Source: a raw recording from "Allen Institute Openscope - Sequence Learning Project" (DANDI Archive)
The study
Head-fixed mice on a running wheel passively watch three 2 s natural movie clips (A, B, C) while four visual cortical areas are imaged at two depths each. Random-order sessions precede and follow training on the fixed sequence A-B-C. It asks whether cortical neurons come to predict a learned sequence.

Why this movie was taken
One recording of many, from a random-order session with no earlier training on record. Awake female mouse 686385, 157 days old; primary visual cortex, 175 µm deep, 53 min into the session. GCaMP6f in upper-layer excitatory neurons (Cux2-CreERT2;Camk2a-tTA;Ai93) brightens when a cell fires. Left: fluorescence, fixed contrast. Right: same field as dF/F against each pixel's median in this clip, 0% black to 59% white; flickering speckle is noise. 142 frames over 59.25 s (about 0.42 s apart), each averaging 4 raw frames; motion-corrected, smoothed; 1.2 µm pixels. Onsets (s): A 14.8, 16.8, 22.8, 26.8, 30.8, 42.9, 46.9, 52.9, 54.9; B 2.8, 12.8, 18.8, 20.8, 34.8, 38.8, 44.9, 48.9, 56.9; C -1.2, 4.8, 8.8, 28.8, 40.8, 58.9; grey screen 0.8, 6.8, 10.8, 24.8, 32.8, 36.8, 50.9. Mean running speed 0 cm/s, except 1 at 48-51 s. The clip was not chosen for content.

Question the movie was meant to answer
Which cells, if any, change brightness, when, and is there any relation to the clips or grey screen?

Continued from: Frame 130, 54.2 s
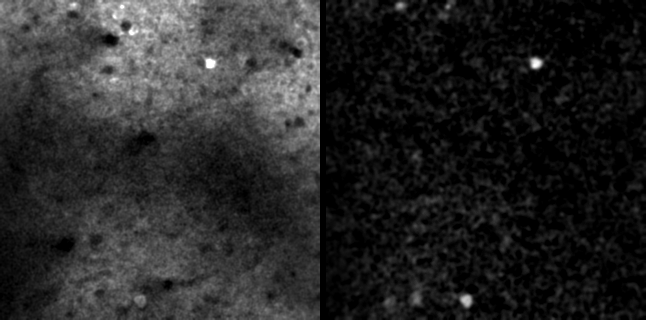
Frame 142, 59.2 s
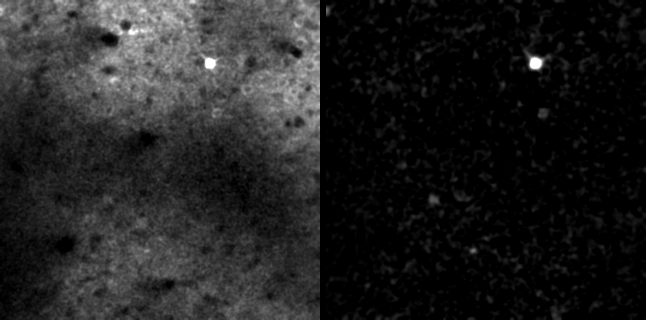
The repeated A fails to call its core cells, and cells shared between clips stand out, so this population is sparse but not divided into exclusive A, B and C groups. The lower-left and mid-left somata, which responded weakly or strongly in all eight earlier As, stay silent, and the shared upper-right soma rises only weakly at 55.5-55.9 s. Repetition alone is a poor explanation, because the second A of the earlier pair drove them strongly at 17.6 s. A lower-right soma fires instead, intense at 56.3 s, and again at 58.0 s in B. A cell below and right of A's mid-left cell is likewise raised at 55.9 s and stronger at 58.4 s.

An upper-field cell flashes at 57.1 s, 0.2 s into B, so late A or early B could drive it. The upper-left cell of 4.6 and 36.6 s then fires in B from 57.6 to 58.0 s, earlier in the clip than before, and the right-edge soma responds in its third B running. The corner soma is only weak in B and was raised at 55.0 s, between two As, so B is not its only drive.

The upper-right soma that fired 1.3 s into A at 54.2 s is intense at 59.2 s, 0.3 s into C, with a process lit that is probably its dendrite. It was quiet at 58.8 s but also rose early in C at 29.0 s, so C's onset probably contributes. Neuropil rises in B and drops by 59.2 s without silencing it. Timing recurs, amplitude varies, and prediction remains untested here.

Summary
Upper-layer excitatory neurons in V1 combine visual drive with local and feedback input, and GCaMP6f reports their spiking as brief calcium transients; in this mouse line single spikes are often missed [PMC8060029], so silent cells may still fire. This population fired sparsely: a few somata at a time, usually in short bursts, with different cells following different moments. An upper-field cell fired 1.2-1.7 s into all five Cs seen that far (0.0, 6.3, 10.1-10.5, 30.3, 42.4 s), and an upper-left cell fired at the end of four of them (0.8, 6.7, 10.9, 42.9 s). Clip A drew a relay: a lower-left and a mid-left cell fired early in eight of nine As, then upper-right cells, with quiet late phases (18.5, 48.3 s). B drove a cell cut by the top edge 1.3-1.5 s in (14.3, 22.3, 40.3, 46.2, 50.4 s; weakly 36.1, 58.4 s), an upper-left cell (4.6, 36.6, 58.0 s) and a central cell (35.7, 39.9 s), whose neighbour fired at 19.8 s. In grey, a top-edge soma fired after each clip type, in six of seven periods, longest at 51.3-52.9 s. Neuropil rose in all nine Bs, peaking about 0.8-1.6 s in, and usually dropped near their end. The change grew with resting fluorescence and was mostly smaller in vessels, so shared input is likelier than stray screen light; focus is not excluded.

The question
The movie answers this largely for timing. Individual somata clearly change brightness, and several do so at recurring phases: the upper-field cell late in C, the lower-left and mid-left cells early in A, the edge-cut cell late in B and the top-edge soma in grey (1.7-2.5, 7.6-8.8, 11.8-12.2, 25.6-26.5, 37.4-37.8, 51.3-52.9 s). Responses vary in size and sometimes fail: grey at 33.6-34.0 s, and the last A from 54.9 s, where the lower-left and mid-left cells are silent. Some cells are not exclusive: one upper-right soma fires in A and late in B (16.4, 40.3 s), another in A and C (54.2, 59.2 s). Cells were matched by position in a field that barely drifts, but with 5-9 repeats per clip selectivity is not firmly measured. Grey drive and clip offset remain unseparated, and prediction is untested.

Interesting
1. The top-edge soma fires after A, B and C, reaching high signal 0.4-1.0 s into grey, with variable duration. It may signal grey or clip offset, perhaps through release from inhibition. I am fairly sure of the association, unsure of the mechanism; it also rises weakly in two Bs (45.8, 49.6 s). Varying grey duration and luminance, and ending clips early, would separate these; silencing interneurons would test disinhibition.

2. Somata fire strongly while neuropil is low or falling (43.7, 51.3 s), and neuropil rises in every B while the cells firing change. Local axons and dendrites may carry shared input that few cells convert to spikes; with gratings, V1 neuropil also responds more reliably than nearby somata [PMC5519560]. I am fairly sure of the dissociation. Labelling axons and somata separately would test its source.

3. Phase-locked cells often keep their timing while their amplitude changes, as in A's weak repeats at 27-32 s and strong one at 47.5 s. In other V1 work, responses to movies are likewise stable in time but unstable in gain across weeks [PMC8397750]. One slow gain is not enough here: A's core cells fail 2 s after a strong response, and a right-edge soma silent in six Bs fires in the last three. Cell-specific gain, adaptation or state could explain this; I am unsure which. Pupil tracking with many repeats, or neuromodulator manipulation, would test it.

